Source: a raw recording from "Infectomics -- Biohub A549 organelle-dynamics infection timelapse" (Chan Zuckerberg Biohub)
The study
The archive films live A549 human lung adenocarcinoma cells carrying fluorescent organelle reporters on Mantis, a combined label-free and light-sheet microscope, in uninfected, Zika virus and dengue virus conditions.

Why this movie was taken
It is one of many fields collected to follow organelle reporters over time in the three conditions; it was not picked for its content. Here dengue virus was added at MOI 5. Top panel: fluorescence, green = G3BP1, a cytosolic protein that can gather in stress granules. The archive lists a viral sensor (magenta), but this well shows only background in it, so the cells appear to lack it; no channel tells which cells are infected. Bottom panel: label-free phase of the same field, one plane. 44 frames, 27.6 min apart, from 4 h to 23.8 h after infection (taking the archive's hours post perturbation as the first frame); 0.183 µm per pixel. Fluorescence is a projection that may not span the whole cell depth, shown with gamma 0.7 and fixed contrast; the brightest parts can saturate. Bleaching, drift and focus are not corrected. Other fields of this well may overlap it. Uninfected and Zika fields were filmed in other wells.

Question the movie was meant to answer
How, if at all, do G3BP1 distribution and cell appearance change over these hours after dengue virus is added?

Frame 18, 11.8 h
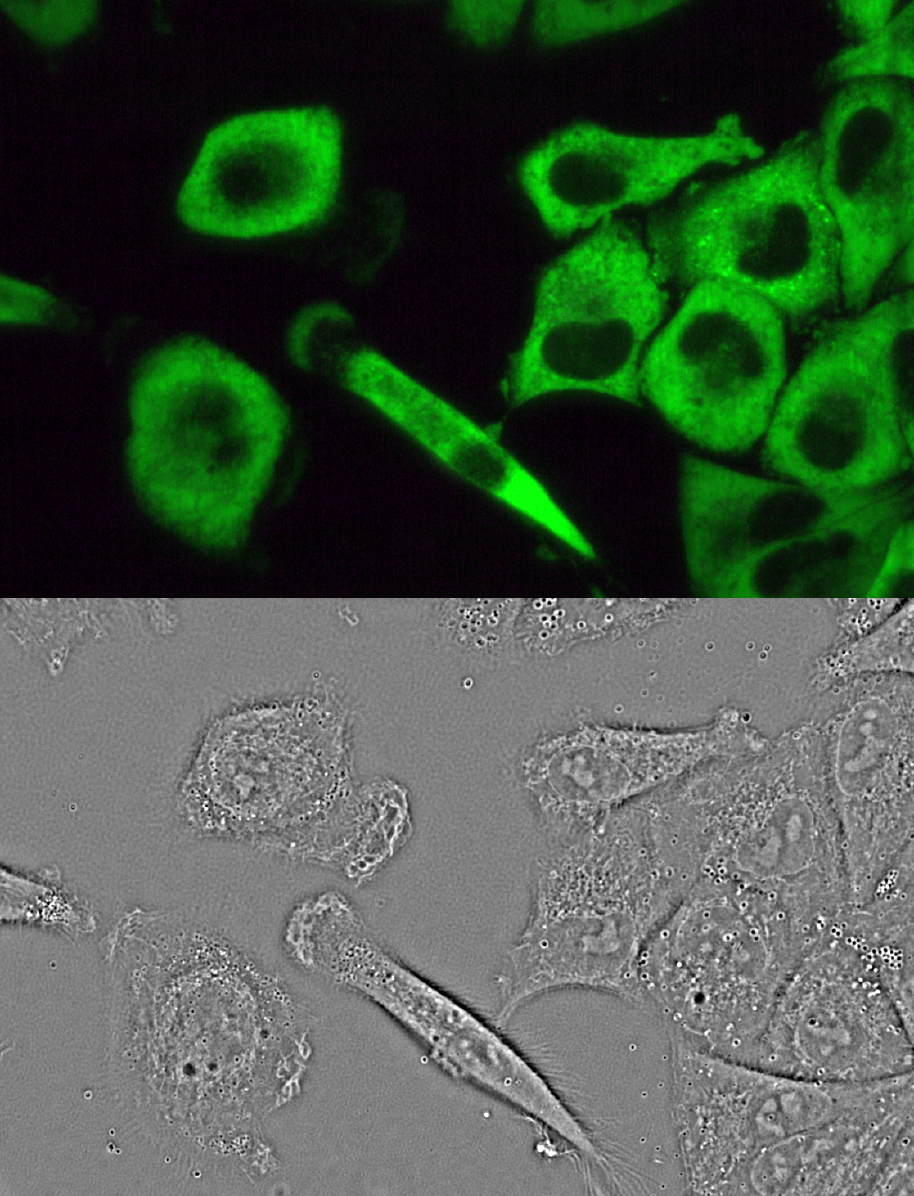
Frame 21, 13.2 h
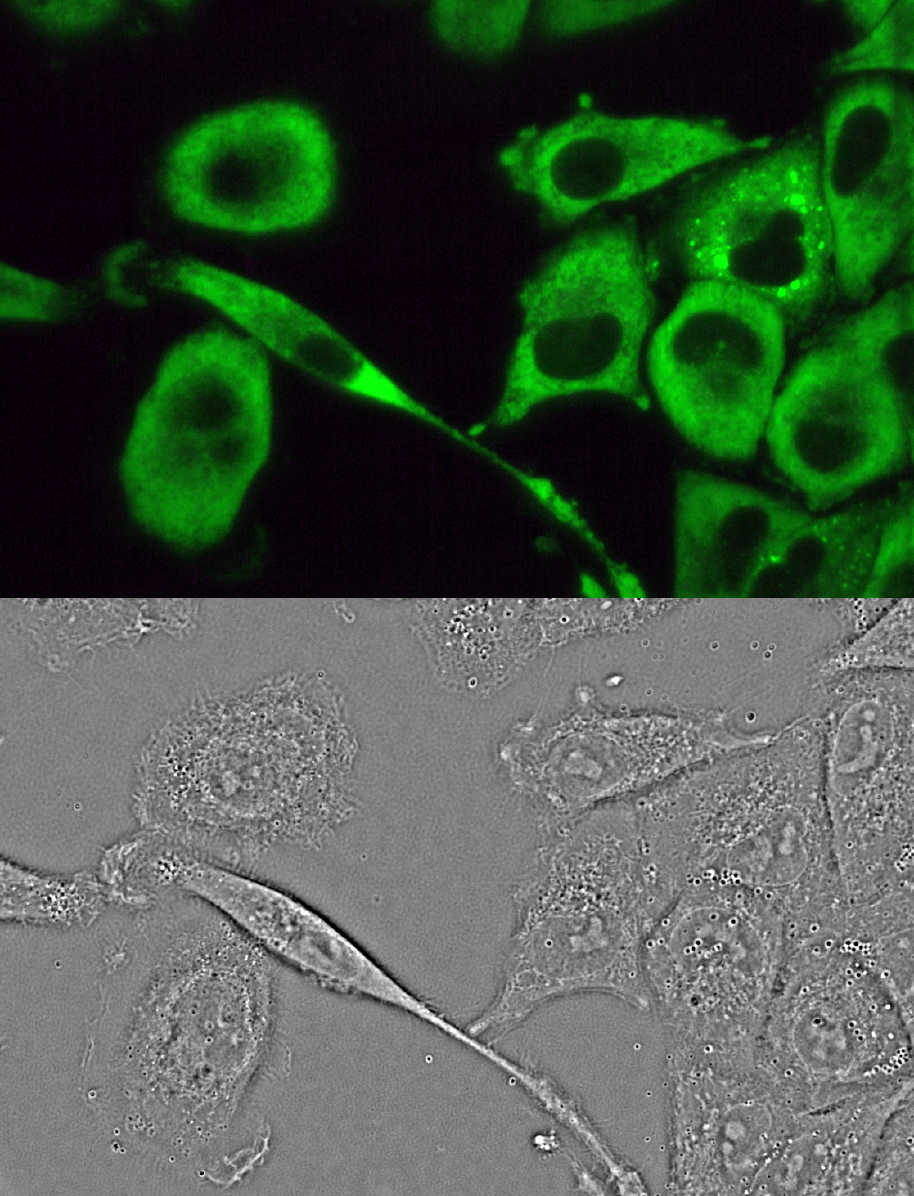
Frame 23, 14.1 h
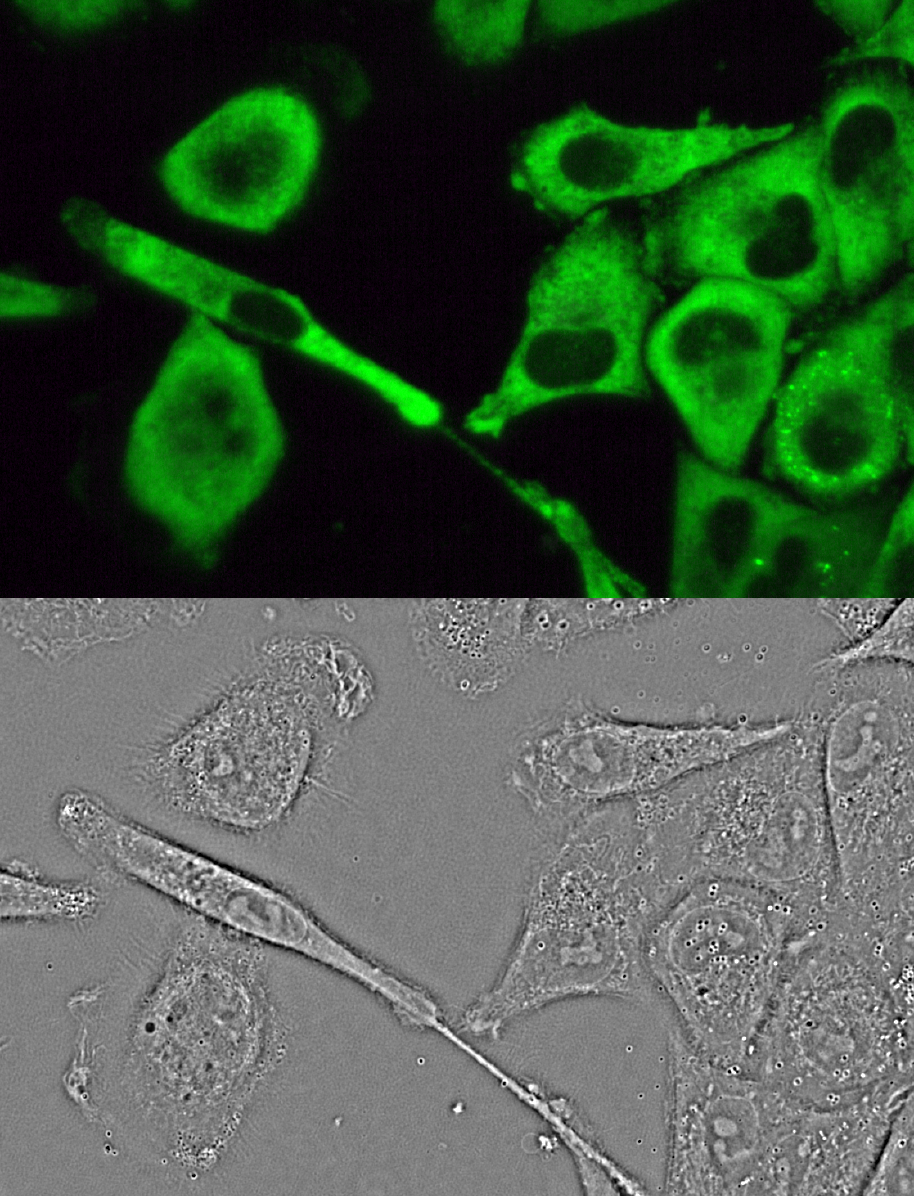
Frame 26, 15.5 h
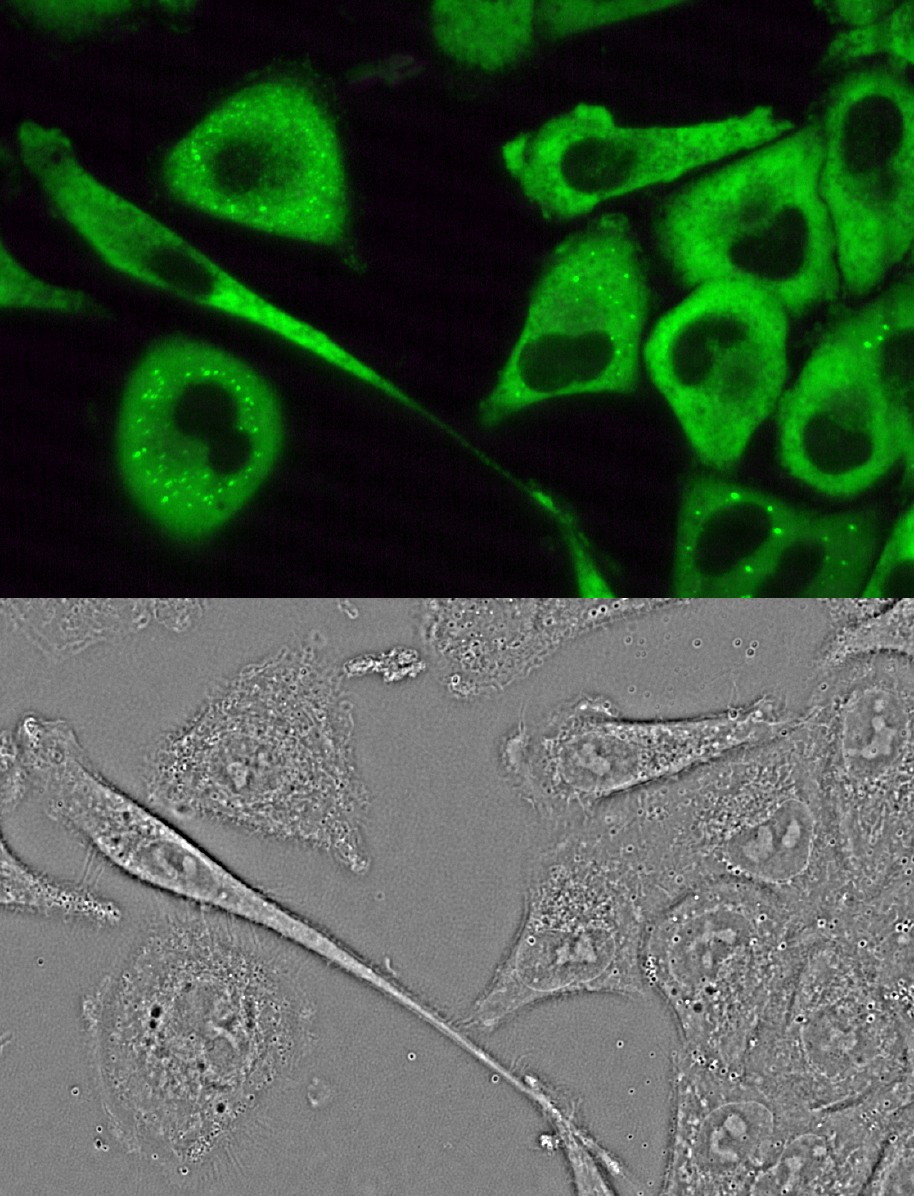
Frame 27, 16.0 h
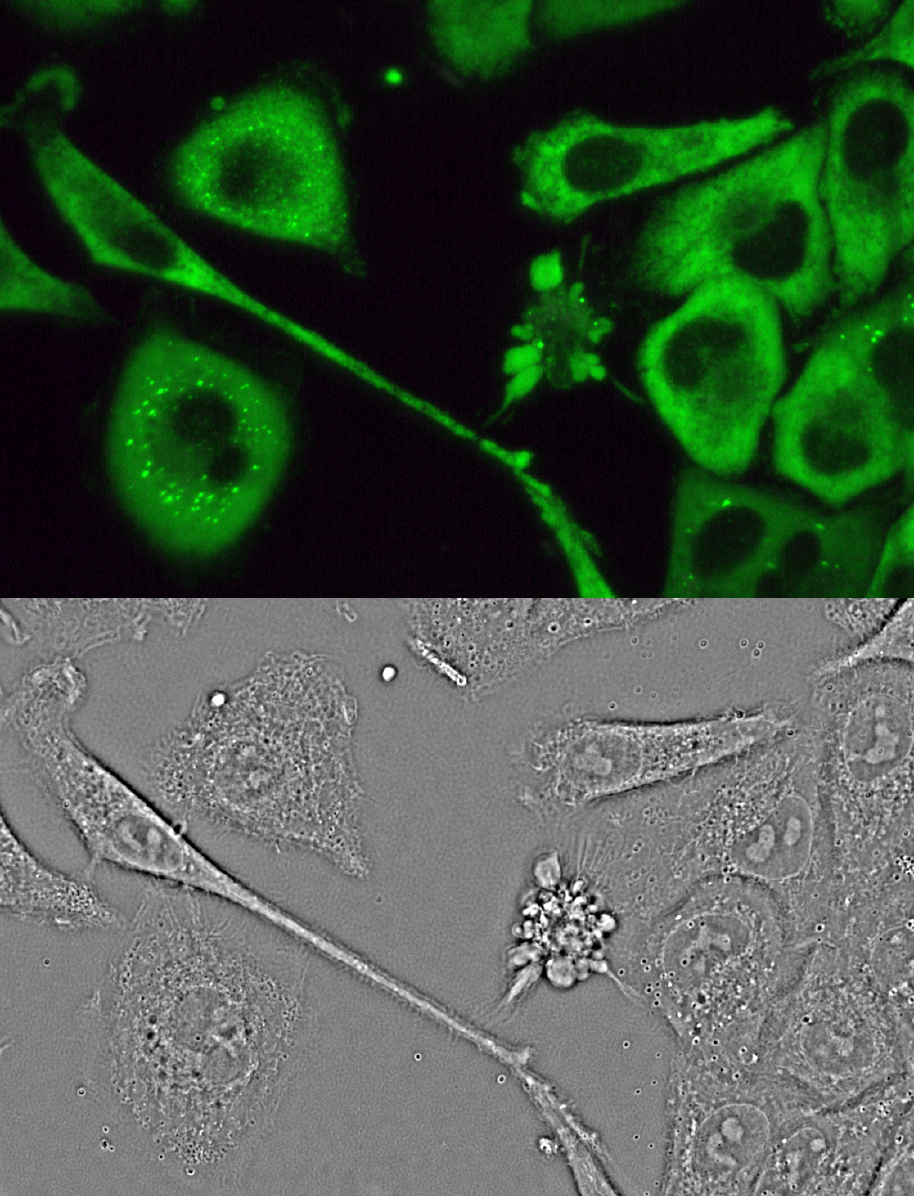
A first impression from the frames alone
G3BP1 condensation is asynchronous and reversible, and recurs in some cells with different strength each time. Seen: the first responder builds coarse foci over about 2 h and loses them within one interval (13.7 to 14.1 h). The lower cluster cell has foci only from about 14.1 to 15.1 h. The elongated cell forms sparse fine puncta (16.4 to 17.4 h), clears, then from 20.1 h forms larger foci grouped on one side of its nucleus that last to the end. The upper dim daughter's second episode (20.6 to 22.4 h) is weaker than its first. Established: stress granules dissolve quickly once translation resumes. Inference: each cell may repeat a cycle of eIF2α phosphorylation and GADD34 recovery, and successive cycles may escalate in some cells and adapt in others. Stress-granule identity and infection are untested here.

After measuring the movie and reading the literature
Stress-protein clumps come and go in dengue-exposed cells
After dengue virus was added, ten followed lung cancer cells all gathered the protein G3BP1 into bright clumps, at different times; five lost the clumps again and lived on, and two of those five formed them a second time, while three kept them for hours.

First, what cannot be tested here: infection of each C2 cell, granule identity, translation, eIF2alpha and GADD34. The cause is therefore borrowed from other systems.

What is seen agrees with most of the first reader's description. I followed 10 cells that could be outlined. All 10 form cytoplasmic G3BP1 foci at some time; 5 lose them and live on; 2 clearly form them again; 3 hold them for hours; 2 die soon after. The first responder builds foci from 11.8 h and has none at 14.1 h, the frame in which a neighbour gains them. The upper dim sister has episodes at 15.1-17.4 h and 20.6-22.4 h, with foci again in the last frame. The outer cell has a faint episode at 16.4-17.4 h and coarse foci from 20.1 h.

Several measurements cut against the stronger reading. The outer cell's gap is clean by count only for two frames, and its last frames before the second episode overlap the first in amount; its clearing rests partly on the images. The upper sister's second episode is weaker in share of signal but has more spots and an overlapping total area. The lower sister has one episode. 'Escalating in some and adapting in others' is one cell each and not supported.

Could the processing have made this? Neighbours change in opposite directions within one frame, so focus, bleaching, drift or display scaling cannot explain it as a whole. The projection may not span the cell and could hide some foci, so a gap may be less empty than it looks; sampling at 27.6 min hides anything faster. Under a strict rule, three dengue fields from two wells rise to 53-97 foci per 100,000 px, two uninfected fields from one well stay at 3-23, and one Zika field reaches 22-34, only just above that noise. One cell in well C4, picked by eye, repeats the cycle: at least 9 spots for four frames, 2-3 for two, then 25-35.

The best explanation is virus-provoked granules of the stress-granule family that can cycle. Such cycling, set by PKR and GADD34, is established for hepatitis C, Newcastle disease and Sendai viruses (PMC7552005), and 'few sporadically oscillating' granules were noted in dengue-infected Huh7 cells (PMC5225315, a check, the nearest paper opened). The main rival for the fine puncta is the RNase L-dependent body of A549 cells (PMC7008361).

No paper accompanies the record. What is left as new is modest: loss and return of G3BP1 foci in a minority of followed dengue-exposed A549 cells, 2 of 10 here plus one elsewhere, out of step with their neighbours. Faster imaging with an infection readout, granule markers and RNase L and PKR knockouts would decide the cause.

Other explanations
1. RNase L-dependent bodies: small G3BP1 puncta, formed in A549 cells given dsRNA, independent of PKR; RNase L also shrinks existing stress granules (PMC7008361). For: fine puncta in the outer cell's first episode and in late cells. Against, weakly: large objects, and full clearance and return. Untested; about 20% for some cells or episodes.
2. Foci moving out of the projected depth: the projection may not span the cell. For: cells change shape, and some fields look softer in frames 33-36. Against: neighbours hold foci in those same frames, and many foci would have to leave the slab together. Under 5% as the main cause, but it could make single gaps look emptier than they are.
3. Stress from imaging, reporter or medium, not virus: against, 2 of 2 uninfected fields show no rise under the same imaging; both are from one well (B1), so a well effect is not fully excluded. About 5%.
4. Paracrine granules in uninfected bystanders, reported for calicivirus (PMC8976915, abstract only). No infection readout in C2. About 15% for some cells.
5. Condensates of dying cells: 2 of 10 cells die soon after foci appear and a third after about 6 h; against, 5 of 10 clear foci and live for hours. About 5%.

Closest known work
Nearest opened: PMC5225315 (Roth 2017; passages). It states that the authors' earlier work found dengue in Huh7 'induced few sporadically oscillating SGs', while no SGs were detectable in their fixed dengue-infected Huh7 cells; it shows translation repression in dengue-infected A549. Same: dengue, oscillating granules. Left as new: frequent foci with loss and return in live A549 reporter cells at 12-24 h.
PMC7552005 (Eiermann 2020 review; passages opened): stochastic cycles of assembly and disassembly in hepatitis C, set by PKR and GADD34, also Newcastle disease and Sendai viruses. Same phenomenon and the mechanism the first reader proposes.
PMC7008361 (RNase L bodies; passages opened): A549 and dsRNA; rival granule type.
PMC3873964 (Ruggieri 2012): the primary report; could not be opened, known only through checks.
PMC5531678 (Zika inhibits SG assembly; abstract only): fits a weaker Zika field.
PMC3555826 (PKR in dengue-infected A549; abstract only): same virus and cell type; no granule cycling in the part seen.

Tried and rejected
A first script failed on an import and the first field-wide count gave no output. A loose threshold counted texture even in uninfected cells, about 44-88 per 100,000 px; I replaced it with a strict size and contrast rule, chosen after seeing the movies. The two spiky cells at the cluster's left edge have a per-cell baseline of up to 10 spots from ruffles; I accept frame 24 in one and frames 28-30 in the other, by eye. I rejected late counts in the first responder as vacuole-edge texture. I drop any claim about lead time between sensor and foci. After frame 38 the C4 recurrent cell is dying and its region is contaminated by neighbours, so its later counts are ignored.

